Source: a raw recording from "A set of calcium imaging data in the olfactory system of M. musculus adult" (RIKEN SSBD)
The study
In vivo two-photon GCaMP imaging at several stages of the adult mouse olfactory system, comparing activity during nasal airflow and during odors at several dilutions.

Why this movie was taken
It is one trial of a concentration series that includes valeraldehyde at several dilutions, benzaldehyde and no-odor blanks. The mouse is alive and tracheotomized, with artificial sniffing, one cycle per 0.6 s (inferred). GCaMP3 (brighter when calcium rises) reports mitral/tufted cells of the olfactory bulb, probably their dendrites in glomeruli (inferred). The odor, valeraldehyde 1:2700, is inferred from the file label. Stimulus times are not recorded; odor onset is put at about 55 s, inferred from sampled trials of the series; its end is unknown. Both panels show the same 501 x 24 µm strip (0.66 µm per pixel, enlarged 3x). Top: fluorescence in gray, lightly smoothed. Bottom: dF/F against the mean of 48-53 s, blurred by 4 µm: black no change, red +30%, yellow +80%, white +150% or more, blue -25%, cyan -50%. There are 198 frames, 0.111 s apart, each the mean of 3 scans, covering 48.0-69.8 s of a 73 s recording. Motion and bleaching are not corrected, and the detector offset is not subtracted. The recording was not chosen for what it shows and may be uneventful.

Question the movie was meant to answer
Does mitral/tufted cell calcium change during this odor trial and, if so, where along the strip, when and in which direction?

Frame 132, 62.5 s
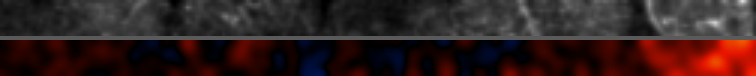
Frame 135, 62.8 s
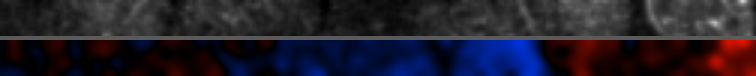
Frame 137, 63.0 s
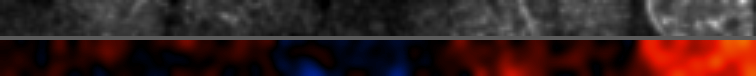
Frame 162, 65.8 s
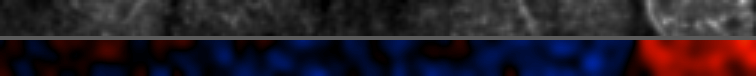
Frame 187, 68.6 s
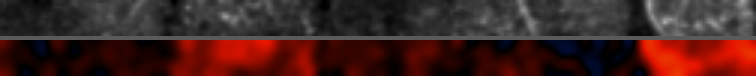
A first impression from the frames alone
Sniff-locked after-pulses last more than 7 s after the main response collapses. Seen: after 62.3 s the glomerulus is driven every 0.6 s, with crests of 40-45% until 66.2 s, falling to about 20% by 69.7 s. Before odor it swung only about 3%. From the notes on other trials: the blank shows about 1% swings at this time, while pulses recur after 1:8100 valeraldehyde. Inference: either residual odor reaches a very sensitive receptor, or prior odor makes the pathway respond to plain airflow. The second would be a short-lived odor-induced gain of mechanical or airflow drive, relevant to a study comparing airflow and odor.

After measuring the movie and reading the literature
Smell center keeps pulsing after odor ends
After a strong smell is switched off, one cluster in a mouse's smell center keeps pulsing with each artificial sniff for at least 7 seconds; leftover odor is the likeliest reason, but the test that would settle it (a nasal flush or an odor sensor) is not in the data.

What cannot be tested comes first: the record has no odor, flow or pressure trace and no nasal flush, so the cause of the after-pulses is inferred. Their existence is seen.

The glomerulus at the right end of the strip responds strongly to valeraldehyde and collapses at about 61.6 s, but it keeps brightening with every 0.6-s artificial sniff until the clip ends. Crests are 23% in the 62.2 s cycle, 39-44% from 62.8 to 66.2 s and 21% at 69.4 s. Pulse amplitude is about four times the pre-odor value. The first reader understated the pre-odor swing and missed the dip and regrowth.

After-pulses appear in 4 of 4 odor trials, weakest after benzaldehyde, and in 0 of 1 blank. This is one glomerulus in one mouse, one trial per condition. Image shift is at most 0.11 um, all five slices of the glomerulus pulse, and none of five other regions changes its swing in this movie. Each frame averages three scans; with 5.4 frames per sniff this blunts pulses but cannot create them or a selective rise in one glomerulus. The excerpt ends at 69.8 s, so 'more than 7 s' is a lower bound. Colour clipping affects the response during odor, not the tail in this trial.

Leftover odor is favoured (about 60%). The tail is largest after 1:300 (103%, against 28 and 25%), where the preceding response was smallest, contrary to a gain set by activity. At 1:300 pulse timing does not change after odor. None of 6 strongly driven region-trials elsewhere gained swing and 3 lost it.

Several measurements go against it. The two weaker dilutions leave equal tails, so only one of two dose steps supports the argument. The level dips and regrows in 3 of 3 valeraldehyde trials. The glomerulus is more active after benzaldehyde than during it. At 1:8100, timing drifts to the airflow value. Four of 20 other odor region-trials gained some swing, as did 1 of 5 in the blank. These leave room for rebound or release from inhibition (about 27%) and, less likely, airflow gain (about 7%).

The blank raises this glomerulus by about 11-12% in the odor window, so trace contamination or a valve effect exists.

The nearest paper that I opened, PMC13066794, shows long odor-specific post-odor activity in mouse mitral/tufted glomeruli, but inverted relative to the odor response. What remains new is small: the same strongly driven glomerulus stays active sniff by sniff, with a dip and regrowth. The 'odor afterimage' paper and the probable source paper could not be opened; Figure 6/S6 of the latter may plot these traces.

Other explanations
1. Circuit after-effect (OFF response, rebound from adaptation or lateral inhibition, 'afterimage'): about 27% as main cause, likelier as a contributor. For: dip and regrowth in 3 of 3 valeraldehyde trials; G5 rises after benzaldehyde; the swell at 63-66 s and later fade are similar in 4 of 4 odor trials. Against: the level after odor is highest at 1:300; 3 of 5 regions strongly driven by benzaldehyde lost swing.

2. Prior odor raises the gain of plain airflow responses: about 7%. For: timing near airflow phase at 1:8100; pulses after benzaldehyde; 4 of 20 non-G5 region-trials gained swing. Against: 0 of 6 strongly driven region-trials gained swing; 3 lost it; inverse order with prior activity at 1:300. The needed test (clean-air sniffs after a flush) cannot be run here.

3. Valve or flow change at odor offset: about 5%. Against: absent in 1 of 1 blank (assuming the same valves switch), G3 swing unchanged in 3 of 3 valeraldehyde trials.

4. Motion, focus, bleaching, display or averaging: under 1%. One 33 um shift estimate in 1:8100 is treated as a failed fit: registering the left part of that strip in sampled windows gave at most 0.13 um.

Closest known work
Nearest opened: PMC13066794, mitral/tufted glomerular imaging in mice. Post-odor activity is odor-specific and long (tens of seconds), but ON and OFF patterns are anticorrelated. Same: long post-odor activity. Left as new here: the most strongly driven glomerulus itself stays active, sniff by sniff, with dip and regrowth, in one glomerulus of one mouse.

PMC3761593 (Patterson et al. 2013, persistence as an 'odor afterimage'): not in the open collection; known only by title and citations, perhaps closest by topic.

PMC3578271 (opened): OFF responses in juxtaglomerular cells, triggered by odor offset. Differs: single cells, transient.

PMC3610170 (opened): apparent offset responses can come from sniff bursts. Differs: sniffing here is artificial and regular.

PMC9352350 (opened): eductors washed to limit odor adsorption and trial-to-trial contamination, so leftover odor is a recognised hazard.

PMC7378796 (opened): sniff-locking without odor, attributed in part to mechanosensation.

PMC4585128 (abstract only): prolonged odor causes habituation, opposite to a gain increase.

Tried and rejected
'Other glomeruli never gain swing after odor' was my earlier claim. Re-tested with bootstrap intervals it fails: 4 of 20 non-G5 odor region-trials rise, 4 fall, 12 do not change; in the blank 1 of 5 rises. The intervals are not corrected for many comparisons and regions are hand-drawn boxes. The claim is narrowed to strongly driven region-trials (0 of 6 rise), a threshold of 35% that I chose after seeing the data.

'All odor-driven glomeruli lose airflow pulses after benzaldehyde' also fails: 3 of 5 (G3, G2b, G2) lose swing; G1 and G4 do not change.

Phase as sole discriminator: rejected, since weak odor and airflow gain both predict intermediate timing.

Colour-panel phase during odor: rejected because of clipping; gray used.

Gray dF/F across movies: the blank baseline is 82, others about 40, so display or gain differs and the display offset is unknown.

Carry-over between trials: pre-odor G5 amp 0.3 in file 24, 2.0-3.2 in files 30, 32, 33. Fits lingering valeraldehyde or lasting gain; untested, order inferred from file numbers.

